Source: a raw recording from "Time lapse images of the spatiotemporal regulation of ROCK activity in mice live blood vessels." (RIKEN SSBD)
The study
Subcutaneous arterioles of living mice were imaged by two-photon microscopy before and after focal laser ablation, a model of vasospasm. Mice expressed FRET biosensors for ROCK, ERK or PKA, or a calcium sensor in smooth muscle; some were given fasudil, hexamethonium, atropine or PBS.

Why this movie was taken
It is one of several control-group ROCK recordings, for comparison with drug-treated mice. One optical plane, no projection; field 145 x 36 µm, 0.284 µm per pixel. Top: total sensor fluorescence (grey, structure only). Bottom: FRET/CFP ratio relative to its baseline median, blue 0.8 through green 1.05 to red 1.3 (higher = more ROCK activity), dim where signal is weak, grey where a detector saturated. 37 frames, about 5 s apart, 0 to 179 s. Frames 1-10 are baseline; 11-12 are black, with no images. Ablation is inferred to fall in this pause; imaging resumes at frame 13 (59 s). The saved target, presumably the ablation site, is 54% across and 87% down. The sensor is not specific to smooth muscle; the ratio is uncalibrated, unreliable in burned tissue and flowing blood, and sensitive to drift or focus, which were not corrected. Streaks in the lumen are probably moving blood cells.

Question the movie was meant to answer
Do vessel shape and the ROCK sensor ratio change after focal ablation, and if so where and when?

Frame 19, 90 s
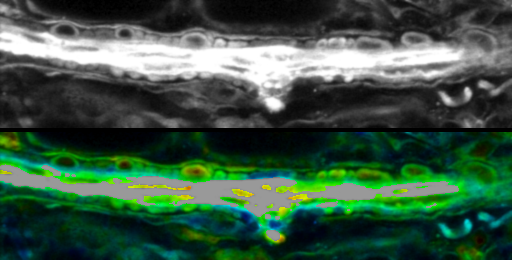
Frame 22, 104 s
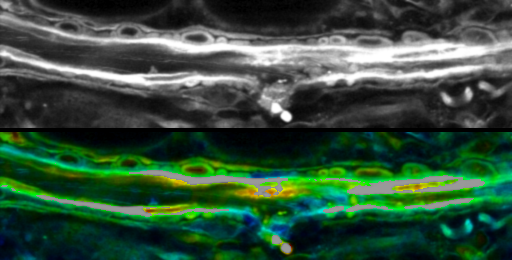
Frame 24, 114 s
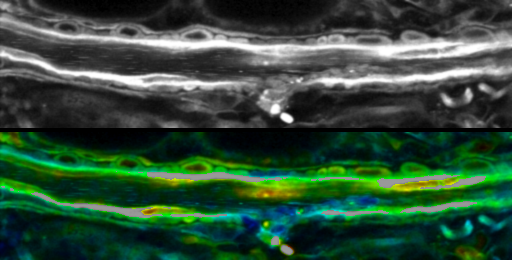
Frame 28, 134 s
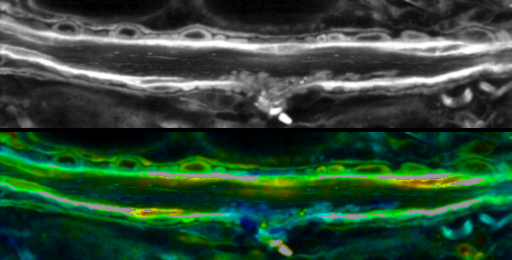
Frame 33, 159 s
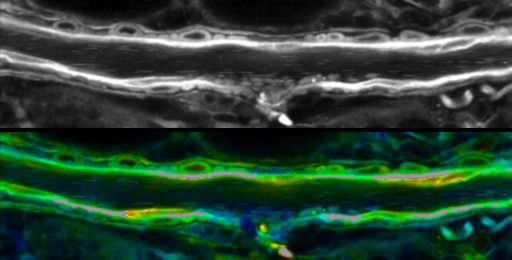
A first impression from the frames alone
The wall facing the injury reads low in ROCK ratio while muscle on both flanks rises. Seen: from about 70-75 s a short stretch opposite the wound reads clearly below baseline, stays low to about 120 s and drifts back toward its start by about 160 s, while probable muscle cells on both sides are raised. Inference: injury signals or light reaching the far wall could blunt ROCK there, or a relaxing signal could oppose it. Bleaching of the acceptor by the laser or overlap with low-ratio wound material could mimic this; the recovery fits permanent bleaching poorly unless cells moved.

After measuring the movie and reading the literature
Wound lowers ROCK sensor ratio in far wall
After a laser damaged one side of a small artery, a short row of cells on the opposite side gradually read lower on a ROCK sensor while neighbouring cells read higher, measured in 3 of 6 movies; one possible reason, not tested, is that muscle cells wrap around the vessel and their far ends were injured too.

What cannot be settled comes first. There is no death marker, muscle marker, z-stack, mutant sensor or raw channel, so the cause of this signal is untested.

The signal itself is there. Laser injury to one wall makes the arteriole clamp down, and a short row of bead-like cells in the opposite wall then parts from its neighbours. Its ROCK ratio is 0.966 +/- 0.009 before injury. The whole upper wall dips at 60-65 s, but from 70-75 s the flanks recover and rise to 1.03-1.07 while this row sinks to 0.87-0.89 at 85-105 s, then returns part of the way to 0.94 by 179 s. In a scan along the wall, only windows at this place fall, by up to 0.076 against a baseline difference of at most 0.016. The row is about 13 um long and faces the wound. The first reader's observation and onset hold; the return to start does not, since the lowest pixels remain at 0.91 against 1.00 on the flanks.

A far-wall fall was measured in 3 of 6 movies: this one and controls 191220_2a and 191128_1a, the latter two with hand-placed boxes. By eye it is present in two more, but offset from the wound in control 191128_6c and on both walls with atropine. It is absent with hexamethonium.

One explanation is anatomical. Arteriolar muscle cells wrap around the vessel, so a wound on one side may injure cells whose far ends lie opposite. The edge to rising neighbours, smaller inward movement of the wall at 75 s (5 against 13 px), and the open bulge at the wound in 191220_2a fit. Several results do not: partial recovery here, no steady loss of sensor in 191128_1a, well-kept cell outlines in 191220_2a, the offset patch in 191128_6c, and at 60 s the right flank had moved in less than the patch. I put this at about one half. Active relaxation of living cells, and chemical effects on the sensor without a ROCK change, remain open.

Could processing have made it? There is no projection or averaging over time. Spatial smoothing, clipping, 8-bit colour and a single moving plane could alter the size. Clipping alone does not explain opposite trends at equal distance from clipped pixels, but a change of cells in plane is not fully excluded.

The source paper was not found, only the record. The nearest paper opened, PMC9205398, shows that hitting a pericyte soma abolishes signal in its processes. What is left as new is the opposite-wall ROCK reading.

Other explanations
1. Living far-wall cells lower ROCK in response to a diffusible or junction-borne signal: about 0.2. For: partial recovery, preserved cell shape, no steady signal loss in 191128_1a. Against: sharp edge to rising neighbours; persistence in two movies.
2. Change in ratio from ions, pH or energy loss in stressed but not dying cells, without specific ROCK change: about 0.1. Not separable here.
3. Different cells in plane, or naturally low-ratio cells brought in by constriction: about 0.1. For: large motion; baseline patch already slightly low. Against: recognisable profiles change hue in place in frames 15-24.
4. Acceptor bleaching by the ablation laser: about 0.05. Against: in the main movie the patch is no lower than expected from the flanks' own dip at 60 s and falls afterwards. Acceptor signal alone was not available.
5. Clipping or smoothing fringe: about 0.05 as the whole cause. A cyan fringe exists along clipped lines at 60-65 s, but later the flanks at equal distance rise while the patch falls, and the patch remains when clipping beneath it ends (frames 28-37).
6. Overlap with wound material: unlikely, since the patch lies outside the inner line across the lumen.

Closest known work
Nearest opened: PMC9205398 (passages). Two-photon ablation aimed at one brain pericyte soma causes total or near-total loss of fluorescence in the soma and extending processes by 5 min, with lumen dilation where coverage is lost. Same: local laser injury affects remote parts of one mural cell. Different: pericytes run along capillaries; no ROCK readout, no spasm, no opposite wall. Left as new: a lowered ROCK ratio on the opposite wall of a constricting arteriole, 3 of 6 movies measured.
PMC9481242 (passages): focal optogenetic activation of arteriole muscle does not propagate along the vessel. Different: activation, not injury.
PMC7383902 (passages): review of in vivo FRET sensors; the effect is not in the passages read.
PMC10942987 (passages): vasomotion after stroke, not relevant.
PMC11548655 and PMC4188025: not opened; ROCK sensor in cultured cells, and calcium sensor in ear arterioles.

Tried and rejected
- Clipping fringe as sole cause: three distance bands and flanks compared. In the 6-9 px band the patch stays near 0.96-1.02, so the low signal is confined to the layer close to the inner line; the flanks at 2-6 px, equally close, rise.
- Chance low stretch: only three overlapping windows fall, beyond the 0.016 baseline difference.
- My earlier statement that the dip begins at 60-65 s is withdrawn: the flanks dip too at those times.
- Full recovery by 160 s: not supported.
- Steady fluorescence loss as a general feature: not supported in 191128_1a.
- 191220_2a and 191128_1a boxes are hand-placed and approximate; the wound-width printout in a check stopped at frame 15, so only frames 13-14 are used.
- Could not be run: death dye, z-stack, mutant sensor, raw acceptor channel, sham laser.

